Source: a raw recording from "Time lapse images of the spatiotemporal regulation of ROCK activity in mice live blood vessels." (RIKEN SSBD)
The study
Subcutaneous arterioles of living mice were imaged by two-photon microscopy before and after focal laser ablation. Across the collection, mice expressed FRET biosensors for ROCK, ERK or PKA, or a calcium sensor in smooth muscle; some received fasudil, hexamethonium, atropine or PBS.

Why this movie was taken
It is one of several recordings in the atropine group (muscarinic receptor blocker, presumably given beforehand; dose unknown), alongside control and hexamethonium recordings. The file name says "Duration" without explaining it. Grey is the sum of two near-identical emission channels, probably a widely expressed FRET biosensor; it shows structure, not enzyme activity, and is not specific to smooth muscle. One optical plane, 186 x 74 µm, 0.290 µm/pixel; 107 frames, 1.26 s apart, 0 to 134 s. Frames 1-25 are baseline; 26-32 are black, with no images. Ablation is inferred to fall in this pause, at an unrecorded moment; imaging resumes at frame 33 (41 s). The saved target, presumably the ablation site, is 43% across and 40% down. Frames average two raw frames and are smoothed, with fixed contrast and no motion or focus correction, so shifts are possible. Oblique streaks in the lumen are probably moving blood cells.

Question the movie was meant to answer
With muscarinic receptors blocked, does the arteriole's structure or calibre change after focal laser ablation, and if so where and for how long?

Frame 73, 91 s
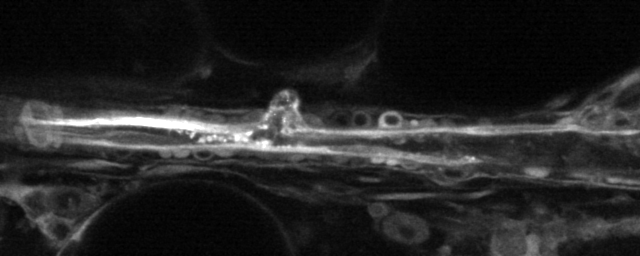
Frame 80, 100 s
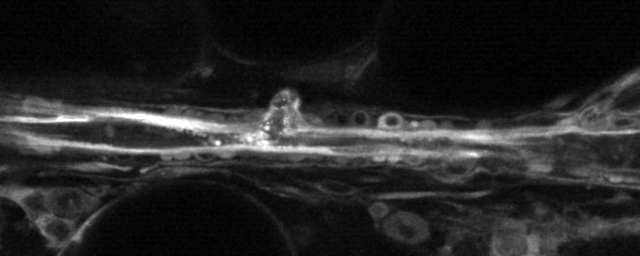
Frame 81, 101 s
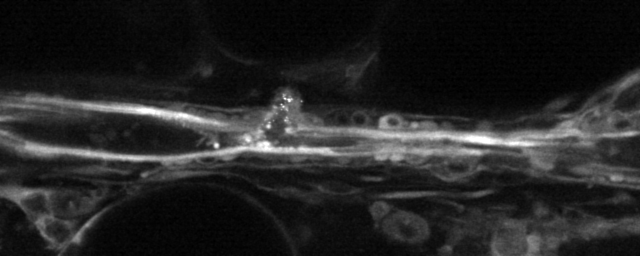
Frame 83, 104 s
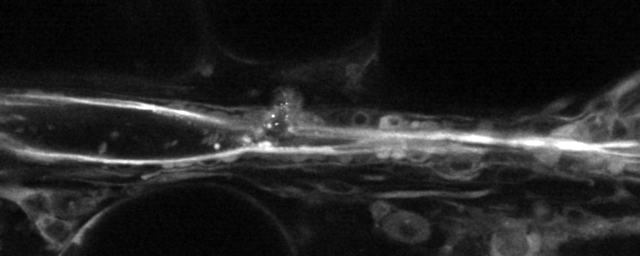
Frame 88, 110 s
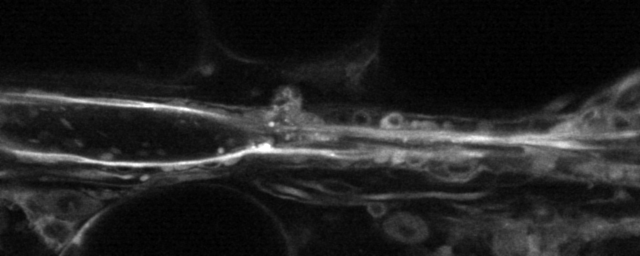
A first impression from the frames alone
The two sides of one arteriole change calibre in antiphase, stepping in the same 1.3 s interval. Seen: from 91 to 100 s the short flank widens while the distal stretch narrows. Between frames 80 and 81 the short flank springs open, and in the same interval the distal linings meet over most of their length. Known: calibre depends on muscle force and on transmural pressure. Inference: a shared diffusible constrictor should not drive the two sides in opposite directions at once. The wound obstruction may split the vessel into two pressure compartments, so one side distends as the other loses pressure and closes on active muscle. Independent muscle programmes, or a tilt of the vessel through the plane, are alternatives.

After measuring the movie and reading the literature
One wounded arteriole, two sides moving oppositely once
About a minute after a laser wound, one side of an arteriole sprang open within 1-3 seconds while the other side closed for several seconds; this opposite movement was seen once, in 1 of 6 recordings, and its cause was not tested.

What could not be tested comes first: pressure, muscle activity, the supply of the right flank and the depth dimension. The cause is therefore inference. The event itself is one opposite swing in 1 of 6 movies, and 1 of the right flank's 4 transitions.

After the wound this arteriole clamps down on both sides. From frame 73 to 80 the left flank widens from 6.8 to 9.7 µm while the right narrows from 10.7 to 7.7 µm. In the next interval the left jumps to 13.9 and the right falls to 4.4; by frame 82 they are 16.0 µm and unresolved. The right closure is spread over frames, from before 80 in places to 82-83 far out, so "the same 1.3 s" is true of the medians, not of every position.

It is unlikely to be optical. Distant tissue mostly holds, tissue beside the right end is drawn in by about 2 µm and released, and fat under the left is pushed out at frame 81. The changed look of the wound pouch and a dip to 0.90 in the upper fat leave room for a small tilt. Averaging of two raw frames hides the order within the step, and smoothing can exaggerate closure.

It is not standing antiphase. The right reopens at frames 87-89 while the left stays wide, and then the sides covary (r = +0.80). The right had also closed at about frames 34-44 with no left opening. In five other recordings both flanks reopen in the same direction. One, atropine 3c, shows the right narrowing before the left partly opens, a sequence I did not retest. Another, 7e, shows sudden opening of one flank without collapse of the other.

I favour two separately supplied segments around a blocked wound, at about 0.5. The right stayed open while the left was narrow and reopened without it; cells only creep. Contracted arterioles close in a threshold-like way, and the nearest paper opened, PMC11021487, reports constriction on both sides of a skin laser ablation with arcades perfusing the arteries, though also lost flow right beside the wound. Independence does not explain the shared instant. Direct pressure linkage predicts that the right stays shut, and it does not. A shared trigger or chance remains; a shift test on one event (rank 1 of 60) cannot decide. Transfer through the wound fits by size, not by direction of closure.

The source paper was not found. What is left as new is a single opposite swing in a known kind of wound response.

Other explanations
Probabilities are not exclusive.
1. Direct pressure linkage (left opening lowers right pressure). For: -0.96 over f70-83. Against: right reopens while the left stays open; first right closure had no left opening; no such step in 5 other movies. About 0.15.
2. Shared systemic trigger (pressure or sympathetic). For: timing; atropine spares sympathetic constriction. Against: no step in 5 other movies, no pressure record. About 0.2.
3. Blood passing from right to left through the wound. For: over f73-80 left +2.9 and right -3.0 µm; over f80-82 +6.3 and -7.7 µm (the latter exaggerated by the zero). Against: closure spreads roughly away from the wound, leaving a pocket at about x=290-360 px, and no cells are seen crossing. About 0.1.
4. Tilt or focus shift. For: the pouch changes appearance at f81 and upper-fat match dips to 0.90. Against: other static tissue holds, the fork is drawn in and released, and left fat moves outward. Below 0.1 as main cause; a small contribution is not excluded.
5. Uniform diffusible constrictor alone. Opposite signs would need different sensitivities on each side. About 0.05.

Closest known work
Nearest: PMC11021487 (opened at passages), laser ablation of mouse dorsal skin arteries and veins. Same: rapid, temporary constriction upstream and downstream, flow stopped in adjoining segments, arteries on both sides perfused by arcading vessels, flow reversal common in arteries. Left as new: a single second-scale opposite calibre swing of the two sides, absent from the passages read.
PMC12941644 (opened at passages): review; contracted arterioles close in a threshold-like way, territories open and close separately. No wounded single vessel.
PMC4188025 (opened at passages): mouse ear arterioles with synchronous vasomotion; spatially uniform calcium signals, not antiphase.
PMC7383902 (opened at passages): intravital FRET review, nothing on this experiment in the passages returned.
PMC8395146 and PMC7067739 (not opened): pial microvasospasm; collateral flow after arterial occlusion.

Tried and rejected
Tilt or stage jump as main cause. Repeated or spliced frames. Sustained antiphase: sign turns to +0.80 after f84. A general property of this wound model: 0 of 5 other movies. Flow direction from cell kymographs: too few cells, weak streak coherence on the right after the wound (0.24-0.27), so supply of the right flank is undecided. Not run: cleaner detector on atropine 3c, outer-wall diameter throughout, the two unopened movies. Not possible here: pressure, z-stack, muscle calcium.
Could processing produce it? Each frame averages two raw frames, so the order within f80-81 is unknown and the intermediate f81 widths may be blends; smoothing and fixed contrast can merge close linings into an apparent closure; one plane cannot exclude part of the apparent size coming from depth. None readily makes tissue move inward on the right and outward on the left together.

